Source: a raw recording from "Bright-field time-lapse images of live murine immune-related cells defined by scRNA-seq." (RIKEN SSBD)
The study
The depositors filmed single live mouse cells, isolated each with an automated cell picker and profiled it by single-cell RNA sequencing, which gave its type. One set covers three cell lines (T cell, leukemia, hematopoietic progenitor); the other covers primary blood CD4+ T, CD8+ T and B cells.

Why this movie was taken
It is one of many recordings pairing a cell's bright-field appearance over time with its sequenced type, and was not chosen for a particular event. This cell was assigned to the leukemia line; that the three lines were imaged as a mixture is inferred from the file name. Single panel, greyscale transmitted light, one focal plane, Nikon Ti2-E, 20x objective. There is no reporter: brightness is optical contrast and depends on focus. 30 frames, 1 min apart, 0 to 29 min; none dropped or averaged. The field is 32 x 32 µm, enlarged 4x (bicubic) to 0.08 µm per pixel, so finest detail is interpolated. The crop appears re-centred on the cell in each frame (inferred), so travel across the dish cannot be read. No treatment, stimulus or control is recorded; medium, temperature and substrate are unknown.

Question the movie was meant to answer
What do the outline, surface and internal texture of this cell look like over 29 min, and do they change?

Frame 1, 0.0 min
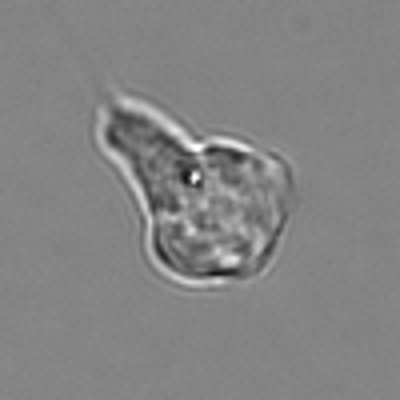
A single mouse leukemia cell is polarised, with a rounded body about 11 µm across and one blunt, thick arm extending several micrometres from it. In leukocytes generally, such shapes come from an actin cortex under myosin II tension: actin polymerisation pushes the membrane out at one end, contraction squeezes the other, and the large nucleus usually sits in the widest part. The mottled body here probably holds the nucleus, overlapped by organelles, but without a label its border cannot be drawn.

The arm could be an advancing pseudopod or a trailing uropod. A faint, straight strand runs at least 8 µm outward from its tip and might be a retraction fibre, favouring a rear, and the opposite margin is thinner and less sharply haloed, as a flattened front might be, though focus could do the same. A notch marks where arm meets body. Beside it lies one strongly refractile granule, probably a lipid droplet or vesicle, a useful landmark for internal movement.

The smooth, continuous outline and lack of blebbing suggest a living cell with an intact cortex. With no stimulus recorded, the movie tests how stable this polarity is over 29 minutes. Re-centring hides travel at first sight, but the faint fixed shading behind the cell can serve as a reference if the stage is steady.

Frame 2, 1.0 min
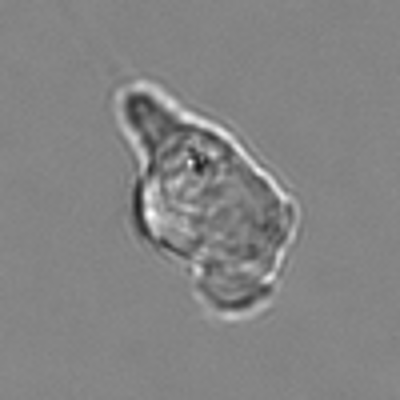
The cell is advancing away from its arm: its centre moves about 6 µm in one minute against the fixed background, and the arm's tip follows by about 5 µm. This makes the arm probably a trailing uropod and the opposite side the front, where a new, smooth, rounded lobe roughly 3 µm long has pushed out. The arm has gone from broad and blunt to a short, narrow stub, and the notch beside it has smoothed into a taut flank. Myosin II contraction at the rear is probably driving cytoplasm forward. The faint strand still trails from the stub's tip, consistent with a retraction fibre.

The lobe meets the body at sharp shoulders, so it could be a pressure-driven bleb or an actin-filled pseudopod; at one frame per minute its growth cannot separate these. The refractile granule now sits within the body near the arm's base, suggesting that the contents have rearranged. Its weaker brightness and the reversed edge contrast on one flank suggest a change in height or tilt, so internal texture is not directly comparable.

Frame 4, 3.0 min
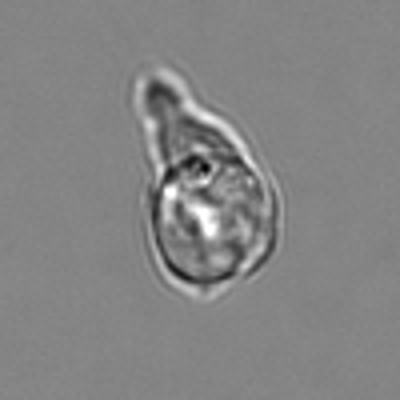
The cell completes one stride, reaching forward and then drawing its rear up to the front while keeping its polarity. By 2 min its leading side had flattened into a broad, low-contrast sheet, with a bent lobe ending in fine projections up to about 3 µm long. That ragged edge favours actin-driven protrusion over the bleb considered earlier, though the projections could be filopodia or retraction fibres. Faint strands trailed from the opposite knob, supporting its reading as the uropod.

One minute later the lobe is gone and the body is round, about 10 µm wide. The foremost edge has not fallen back against the background; the uropod's tip has advanced about 4 µm and the body has filled the place the lobe held. The front therefore probably kept its grip while rear contraction pulled the bulk onto it. The strong halo and bright centre fit a thicker, lens-like cell, so they need not mean new contents. The uropod has drawn out into a tapered neck, so its earlier shortening was transient. The granule remains near the uropod's base, where leukocytes commonly gather organelles behind the nucleus. A small crescent on the front flank may be a new protrusion or a remnant.

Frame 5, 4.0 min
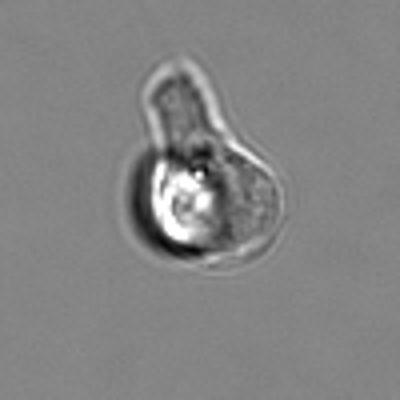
The cell keeps moving away from its arm, by about 2-4 µm against the background, while separating into a thick part and a thin, spread part. A low-contrast, finely granular lobe about 5 µm wide now fills one flank behind a smooth, thin margin. It occupies the side where the small crescent lay, which favours the crescent having been a new protrusion rather than a remnant. Actin-driven spreading against the dish would explain a flat lobe, but the cell could also have rolled or tilted.

Opposite it, the body forms a compact, strongly refractile dome, probably the nucleus and bulky organelles; its dark rim and bright interior depend on height and focus. The arm has refilled from a tapered neck into a blunt, parallel-sided process about 4–5 µm wide, its trailing strand barely visible. Its tip has nevertheless followed the cell forward by about 3 µm, so it is still behaving as a rear, probably one under slackened contraction, rather than as a competing protrusion. The granules stay at its base, so the organelle arrangement outlasts the changing outline.

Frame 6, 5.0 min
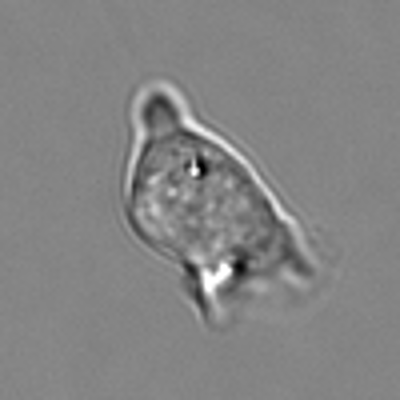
The cell is spreading again at the end opposite the arm, and its leading edge gains about 6 µm while the uropod's tip moves up by only 2-3 µm. A faint, thin veil now reaches several micrometres past the body between two pointed ribs, much as at 2 min, so the flank lobe of 4 min was brief. Actin polymerisation probably drives the veil; the ribs could be folds, ruffles or bundles. The strongly refractile wedge at its root may be membrane lifting there, or the abrupt step from thick body to thin sheet.

The arm has shortened from about 7 to 3–4 µm and narrowed into a rounded knob, while the body has become a tapered, evenly granular mass. Rear contraction pushing cytoplasm forward would explain both, as expected of a uropod. The bright dome has vanished, so it mostly reflected cell height or focus, and my link to the nucleus was weak. The granule stays on the arm's side, suggesting that the internal axis persists while the edges remodel.

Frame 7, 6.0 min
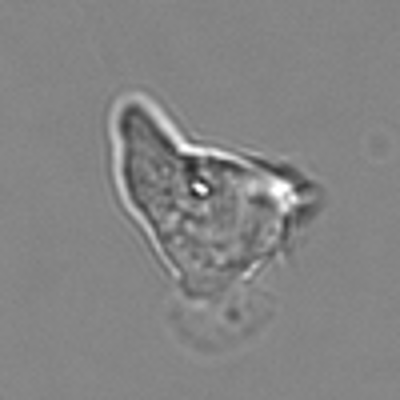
The cell advances as a whole, about 7 µm in the minute at both ends, behind a broader, smoother front. Opposite the arm, the ribbed veil has given way to a thin fan about 9 µm wide and 4–5 µm long, with a continuous curved margin. The fan is nearly free of granules apart from one dark spot, which fits a lamellipodium whose dense actin network excludes organelles; a very flat bleb is less likely but not excluded.

The fan meets the body without a bright wedge, so the wedge at 5 min was more likely a lifted fold or ruffle than the step in thickness I suggested. A similar refractile, pointed fold now marks the flank corner, probably a poorly attached or retracting part of the front.

The arm's knob and neck have merged into a broad, finely granular cone. Because the tip moved up with the cell, this is probably a relaxing constriction in a rear that is being carried along, rather than cytoplasm surging backward. Straight flanks between these corners suggest a cortex under tension. The granule remains near the arm's base, so the internal axis still holds.

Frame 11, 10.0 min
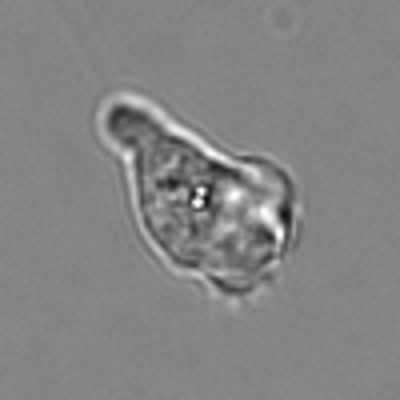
The cell is migrating away from its arm, steering by raising and dropping protrusions. By 7 min the fan was gone and lobes pushed out on both flanks and ahead. By 8 min one flank lobe had been absorbed, leaving an elongated cell with a ruffled, thin-veiled front, a frayed wedge a minute later. Local actin protrusions probably compete while rear contraction draws in the losers.

The cell covers about 12 µm in these four minutes, roughly 3 µm/min. An out-of-focus speck beside it passes rearward by the same amount as the background shading, so it is the cell that moves. With strands still trailing behind it, the arm is now best read as a uropod.

By 10 min the body is compact, with folded margins and fine projections. Its foremost edge has not retreated since 9 min, while the uropod's tip has advanced about 5 µm, so this is again mainly the rear catching up. The bright patches at the front are probably ruffles or thickness. The granule now resolves clearly as a pair, still in the body near the uropod's base, with a separate dark body lying between it and the uropod from 7 min on.

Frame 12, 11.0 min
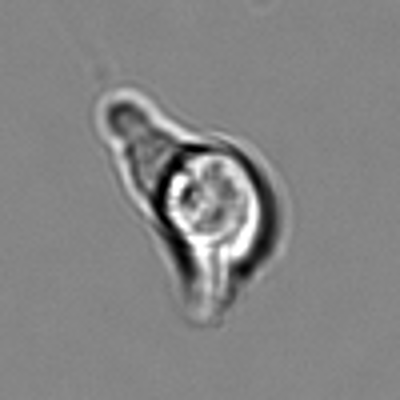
The cell has gathered most of its body into a tall, rounded mass while reaching forward through one narrow process, and has gained about 2 µm at both ends. The broad, folded front has drawn in, and a tapered extension about 3-4 µm wide now projects from near the fringed lobe seen at 10 min, angled away from the uropod's axis. Cortical contraction probably thickens the body while actin protrusion or adhesion holds the process out, so tip-to-tip length stays near 20 µm. Its lengthwise ridges could be membrane folds or actin bundles, and it may be a tethered remnant of the old front rather than new growth.

The dark rim and bright interior report the body's lens-like height, so the mottled disc inside cannot be called the nucleus. The granule pair is no longer distinct, probably defocused or displaced.

The uropod keeps its knob and faint trailing strand. The outside speck has again shifted rearward by roughly 2 µm with the background, so migration continues, though more slowly than in the first ten minutes.

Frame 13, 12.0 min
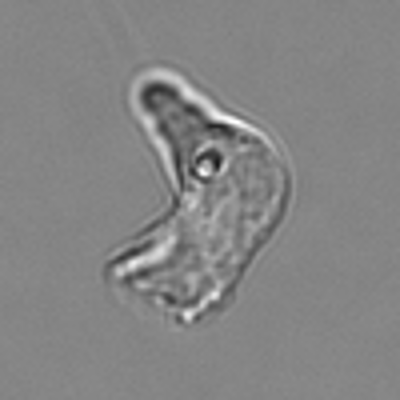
The cell has collapsed its tall dome and respread, pouring its bulk into a broad front that turns away from the uropod's axis. The narrow process of 11 min has widened within a minute into a thin, granular fan about 10 µm across, so it was more likely a live protrusion or foothold than a passive remnant. Relaxed cortical tension together with actin-driven spreading would explain this; tip-to-tip length stays near 20 µm. The cell's centre shifts about 3 µm toward the fan, almost at right angles to its earlier course, while the uropod advances less than 1 µm. The turn is therefore a real displacement of the body around a nearly still rear.

A sharp bend marks the flank on the inside of the turn, and a pointed, ridged corner about 5 µm long could be a further protrusion or a folded, retracting edge. The bright, irregular leading rim is probably ruffling.

The uropod keeps its knob, with faint strands behind. A strongly refractile body about 2 µm wide now stands out near its base, so the granules were probably defocused at 11 min rather than dispersed. Whether the former pair has fused or merely overlaps is unclear.

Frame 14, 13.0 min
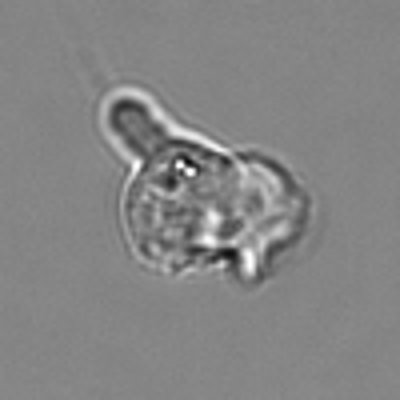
The cell has abandoned the front it was building and is protruding from the opposite flank. Its centre swings back by about 3 µm, undoing most of the previous minute's turn, while the uropod's tip hardly moves. The turn at 12 min was thus real but lasted only about a minute. The pointed corner and the fan have been drawn in, and the body has rounded to about 9 µm, filling the former bend. A lobe about 5-6 µm long now bulges from the once smooth outer flank, nearly free of granules and crossed by curved ridges. Those ridges favour a ruffling, actin-driven lamella over a simple bleb, though a pressure-driven start cannot be excluded. The dark, frayed margin and bright stub between old and new fronts are probably folded membrane left by the retraction.

The uropod has narrowed into a parallel-sided process about 3 µm wide, with its trailing strand clearer, so rear contraction has probably resumed. The granules again resolve as two bright points about 1 µm apart near its base: they had overlapped or defocused, not fused. The rear thus stays put while the front is rebuilt.

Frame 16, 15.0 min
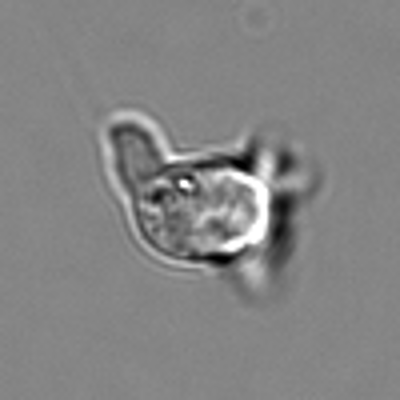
The cell has stopped making headway: since 11 min its centre has swung from side to side but ended less than 2 µm from where it was, and its uropod has stayed in place. By 14 min the flank lobe and frayed margin had merged into a smooth teardrop, led by crumpled ruffles and a faint veil 4-5 µm long. The cell thus rebuilt a single front on the side of the 13 min lobe.

A minute later it has pulled that front back by 1-2 µm and probably lifted it off the dish. The body is narrower, about 8 µm, and ends in a strongly refractile rim. The blurred fringes beyond it span roughly 13 µm, so the front has left the focal plane, probably as an upward-folded, poorly attached lamella; a front without a grip would also explain the stall. Cortical contraction may be steepening the body behind it, though tilting of the whole cell could produce the same contrast.

The uropod has thickened to about 4 µm and now meets the body at a sharp bend, so the front has swung around a more stable rear. The granules stay near its base; one bright point probably means overlap or defocus, as before.

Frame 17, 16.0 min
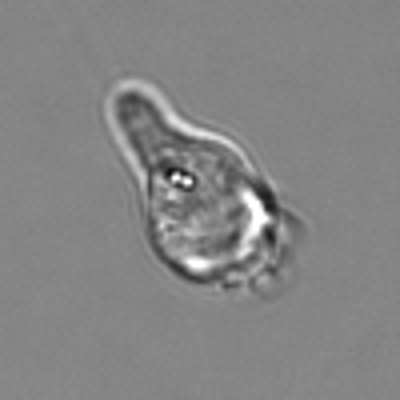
The cell is withdrawing the lifted front and swinging its body back into line with the uropod. Its centre moves about 3 µm, mostly across the direction of the abandoned front, while the uropod's tip creeps about 1 µm. The blurred fringes of 15 min have shrunk to a faint flap and a few crumpled folds and beads 1-2 µm across, hugging the leading margin. This supports a poorly attached lamella that peeled up and was then pulled in. The uropod outline stays sharp in both frames, making a tilt of the whole cell less likely. The beads are probably folded excess membrane, but small blebs cannot be excluded.

The sharp bend at the uropod has opened into a smooth, tapered neck, and the body has widened to about 10 µm. The body's own swing probably straightened the bend, with tension evening out the flanks. The refractile front rim has broken into patches, so the front is probably less steep.

The granules again resolve as a pair about 1 µm apart, confirming that the single point was overlap or defocus. They remain near the uropod's base through another front collapse.

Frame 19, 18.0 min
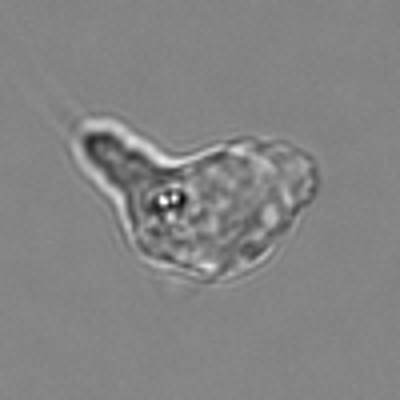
The cell sets off again, and to one side: it plants a new front on the flank and then moves its body onto it. At 17 min it flattened into a wedge, sending out a ridged process about 6 µm long while the old front shrank to a frayed margin. A minute later the centre has shifted about 5 µm in the direction of that process and the uropod's tip has followed by about 4 µm. A thin, scalloped lobe now stands where the process was. A narrow process likewise preceded a broad front and a shift of the body at 11-12 min, so such ridged processes are probably footholds from which actin polymerisation spreads a new front. The ridges could be folds or actin bundles.

The bright front rim has disappeared and the body is evenly granular, consistent with a flatter cell, though focus contributes.

The uropod bends again where it meets the body, so the realignment at 16 min was brief. Two straight strands still trail at least 6 µm behind it, now clearer. They are probably retraction fibres pulled taut as the cell advances. The granule pair, dim at 17 min, is sharp again near the uropod's base, so the rear has survived another turn.

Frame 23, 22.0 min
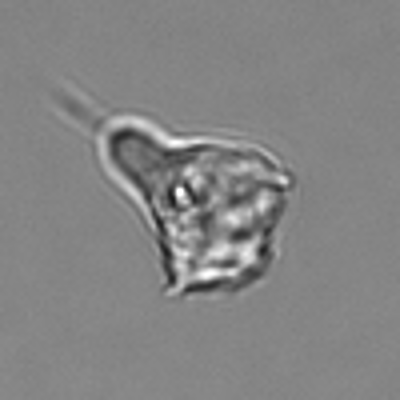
The cell resumes steady migration, covering about 10 µm in four minutes by alternately extending its front and drawing up its rear. At 19 min the flank front was gone and the body had rounded to about 11 µm, but a forked, ridged process about 5 µm long opposite the uropod carried the leading edge roughly 6 µm further. By 20 min the cell had flattened to about 20 µm long, with a blunt front and a second lobe beside the uropod. That lobe was gone a minute later, leaving a teardrop with one narrow process, so it was probably a losing protrusion drained by cortical contraction. By 22 min the front is a crumpled edge about 13 µm between two pointed corners. The leading edge has held its place while the uropod's tip moved up about 4 µm, so the folds are probably membrane bunched against a front that is still anchored. Narrow processes again precede broad fronts, supporting the foothold idea, though frames a minute apart cannot give the cycle's period.

The granule pair swivelled between 19 and 20 min, suggesting stirring of the cytoplasm, and now overlaps near the uropod's base. The trailing structure now shows a dark core between bright edges, so the two fibres I described at 18 min may be the edges of one defocused tether.

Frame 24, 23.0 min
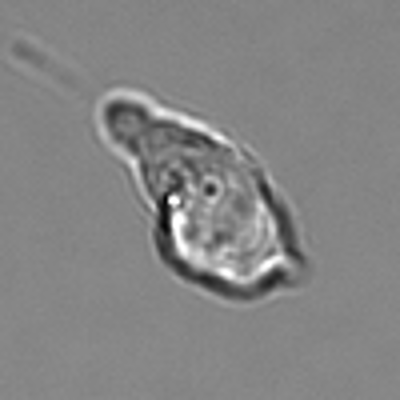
The cell smooths its crumpled front and stretches along the uropod's axis, lengthening from about 18 to 21 µm. The gain is at the front, which advances about 4 µm while the uropod's tip moves only about 1 µm. The two-cornered edge has become a rounded front with one small point, so the corners were probably folds that were mostly drawn in or used up by spreading. A thick dark rim lined by a bright band now borders the front, the reverse of the uropod's edge contrast. The front therefore probably lies at a different height or slope, rather than containing new material.

The uropod has pinched into a knob about 3 µm wide, consistent with renewed rear contraction. The dark core behind it now lies about 7 µm from the tip, and its link to the knob has faded. The cell's own advance is too small to explain this, and the core has shifted rearward against the background too. It is therefore not a mark fixed to the dish, and is more likely a thickening in a stretched tether, though shed membrane is possible.

One bright point lies at the flank and a dark, ringed spot about 3 µm away. They may be the granule pair separated and at different heights, though the spot could be another vesicle.

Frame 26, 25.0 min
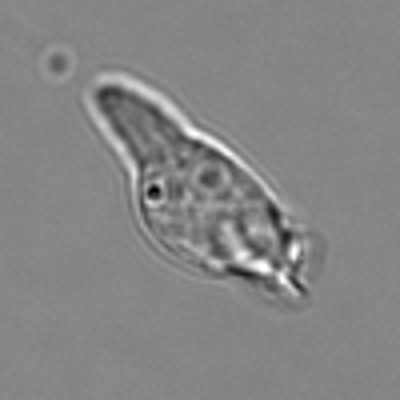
The cell pauses to spread a thin, ragged sheet, then surges past it. By 24 min a low-contrast lobe about 6 µm long, with fine edge projections, has formed opposite the uropod, probably an actin-driven lamella; the cell's centre has hardly moved. A minute later the centre has advanced about 4 µm and the leading edge about 5 µm. Refractile folds, a spike and faint flaps have replaced the sheet, to one side of where it lay. Part of the sheet was probably overrun or drawn in while another part carried the front onward.

The uropod first stays knobbed, then fills into a blunt arm about 7 µm long. Its tip moves forward by about 4 µm, so the cell lengthens to about 24 µm because the front outruns the rear, not because the rear extends backward.

The dark core behind it has rounded into a bead and moved nearer the tip. At 24 min it approached a cell that was standing still, and at 25 min it followed the advancing cell by about 5 µm. It is therefore not fixed to the dish; a recoiling membrane tether that drags it along fits well.

The granule, now dark, probably from a focus shift, stays about as far behind the front of the uropod as before but has come to lie against one flank. The larger ringed spot changes its distance from it, so it is more likely a separate vesicle than its partner, if it is the same spot throughout.

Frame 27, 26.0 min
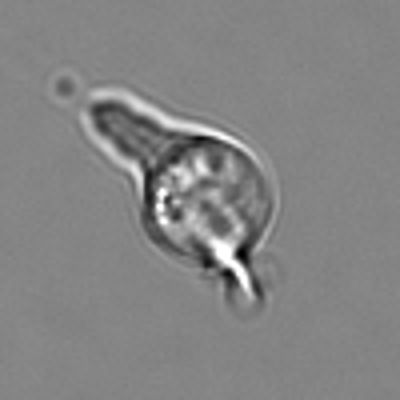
The cell draws its rear up behind a front that is still advancing, gathering its body into a taut sphere about 10 µm across and leaving one narrow, ridged process about 5 µm long. Against the background the centre moves about 5 µm forward, the process carries the leading edge about 4 µm on, and the uropod's tip gains about 6 µm. The flaps and spike of 25 min have mostly gone. Cortical myosin contraction pulling on a front that still grips probably does this; the remaining process could be a tethered fold or a foothold for the next front, as at 11 min.

The uropod is not drained: it stays about 4 µm wide and 6 µm long, now sharply set off from the sphere. Shortening of the cell to about 21 µm therefore comes from the rear gaining on the front. Contraction is probably uneven along the cortex, and lengthwise streaks in the arm may be folds or cytoskeletal bundles.

The trailing bead has been pulled along by about 8 µm and closes to within 2 µm of the tip, as a bead on a shortening tether would. Near the uropod's base, two dark points about 1.4 µm apart, edged by bright patches, may be the granule pair again. The ringed vesicle cannot be followed through the thicker body's lens-like contrast.

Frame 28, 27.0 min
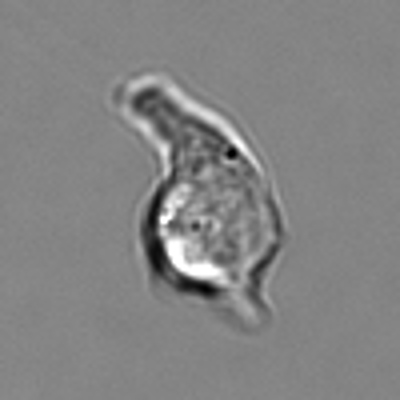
The cell backs up for the first time by more than a micrometre: its centre slips about 4 µm, its front process is drawn back with it, and the uropod's tip moves rearward by about 2 µm. The front probably lost its grip here, so that cortical tension and the still-attached rear pulled the body back. The sphere relaxes into a teardrop as cytoplasm moves into the uropod's base. The sharp junction seen at 26 min is now a broad, granular cone, while the uropod's end has narrowed to a knob about 3-4 µm wide. Tip-to-tip length stays near 22 µm.

The narrow front process has become a wider, low-contrast stub. It could be a foothold beginning to spread, but with its tip displaced it is at least as likely to be unfolding passively. The bright crescent inside the dark leading rim probably marks a steep margin.

The trailing bead now almost touches the uropod. It has kept its place against the background this minute, so the contact comes from the cell retreating onto it, not from further recoil of the tether. A crisp dark granule about 1 µm across lies on the flank opposite the pair I identified at 26 min, so that identification was probably wrong unless the contents rearranged.

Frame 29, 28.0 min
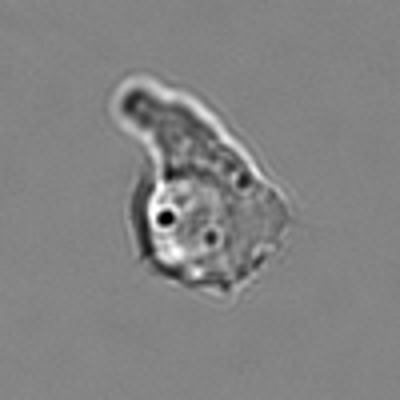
The cell goes on losing ground at its front, which falls back about 3 µm more while the uropod stays where it is, so the cell shortens from about 22 to 19 µm. The narrow front process has been drawn in, and the stub I considered a foothold at 27 min has not advanced, though it may have been absorbed into the sheet now spreading along the neighbouring flank. That low-contrast, nearly granule-free sheet, about 5 µm wide and ending in an angular edge, is probably actin-driven lamella. Its small dark folds could be ruffles or membrane left by the retraction.

The thicker part is now a rounded mass bounded toward the uropod by a dark arc. This could be the nuclear edge or a step in cell height. The uropod keeps its knob on a broader, straight-flanked cone, and the trailing bead is no longer distinct, either taken up or hidden beneath the uropod that backed onto it.

Three dark granules are now visible, the largest about 1.4 µm wide and opposite the flank granule. The cell therefore probably holds several vesicles or droplets, and my long-followed "pair" may not always have been the same two.

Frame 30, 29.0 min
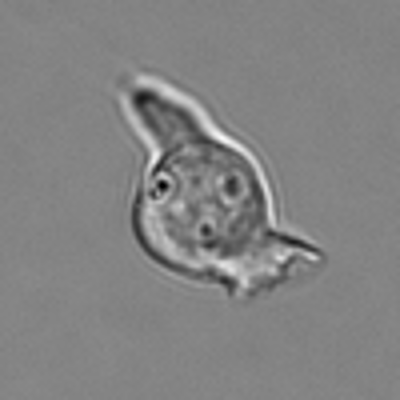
The cell rounds up again and gathers its flank sheet into a ragged front on the side away from the uropod, ending the movie still polarised but almost stationary. Its leading edge regains about 2 µm and the uropod's tip does not move. Cortical contraction probably shapes the body into a taut dome about 11 µm across. The new front, roughly 8 µm wide, has a straight rib on one side and a crumpled margin, so it could be spreading from a foothold or already folding back.

The uropod has narrowed to a smooth, tapered arm. The dark arc at its base now runs into the body's outline, so it was more likely a step in height than the nuclear edge. A faint spot reappears at the tip, in the place on the dish where the bead lay at 26-27 min, so it was probably hidden at 28 min rather than taken up.

The three granules keep their arrangement. The largest now resolves into two points about 1 µm apart near the uropod's base, partly restoring confidence in the "pair". Over 29 minutes, then, the front is repeatedly rebuilt while the rear persists and the cell travels some 64 µm, always with the uropod behind until the brief retreat of the last minutes.

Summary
The cell migrates with a long-lived rear while repeatedly rebuilding its front. In leukocytes generally, actin polymerisation extends the front and myosin II contraction shapes a uropod; no label tests this here. The arm present at 0 min stayed on the same side to 29 min, varying between broad cone, knob and tapered process, and the cell travelled away from it, so it is very probably a uropod. Against the fixed background shading, the cell covered about 38 µm in the first 10 min, hardly advanced from 11 to 16 min, covered about 27 µm from 16 to 26 min, then slipped back 4-5 µm: some 64 µm net. An outside speck kept pace with the background from 6 to 15 min, which supports this. Thin sheets or fans spread at 2, 5-6, 12, 18 and 24 min. Several roundings (3, 10, 26 min) were not recoil: the leading edge held or advanced while the rear caught up. True losses of the front came at 14-15 and 26-28 min. During the pause the front swung from flank to flank around a still rear. A tether-like strand trailed the uropod in nearly every frame up to 27 min; a bead on it was dragged along to 26 min. The cell shows no division or obvious death.

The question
Outline and surface: answered clearly at one-minute resolution. The outline changes nearly every minute around a persistent arm: rounded body (0 min), smooth fan (6 min), compact body with fringed front (15 min), elongated teardrop (23 min), dome with ragged front (29 min). The surface alternates between smooth flanks and folds, ribs or veils.

Internal texture: answered only partly. Refractile granules recur about 7-11 µm from the uropod's tip, but switches between bright and dark and the reversed front rim at 23 min probably reflect height or focus. The nucleus cannot be outlined and granule identity is uncertain. Two other recordings of the same line show mostly round cells with small protrusions, and a third rounds up at both ends of its record, so this steady polarity is not shared by every leukemia cell.

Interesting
1. The rear outlasts many fronts and stays behind a travelling cell. In neutrophil-like cells, RhoA/ROCK/myosin II activity makes a strong rear refractory to new front signals [PMC8595366]; something similar may anchor polarity here. Persistence and direction are well supported; the mechanism is a guess. Test: image myosin II and F-actin reporters in uncropped fields, then inhibit ROCK.

2. Progress seems to depend on whether the front keeps its grip. Narrow, ridged processes were followed by movement of the body toward them at 11-12 and 17-18 min, as footholds would be. When the front peeled up (15 min) or was drawn back (27 min), the cell stalled or slipped. Confidence is moderate; grip was inferred, not seen, and stage movement or flow cannot be wholly excluded. Test: image F-actin with interference reflection or TIRF every few seconds, on adhesive and non-adhesive surfaces.

3. The prominent granule keeps its distance from the uropod's tip but drifts sideways, from the notched flank (0-5 min), through the midline (8-10 and 14-16 min), to the opposite flank (24-25 min). The organelles may have been stirred or the whole cell may have rolled slowly about its axis; a change of granule is also possible. In dendritic cells lysosomes gather at the uropod and support its contraction [PMC8184920], but nothing here identifies these granules. Confidence is low. Test: label lipid droplets, lysosomes and the nucleus, and take fast z-stacks.

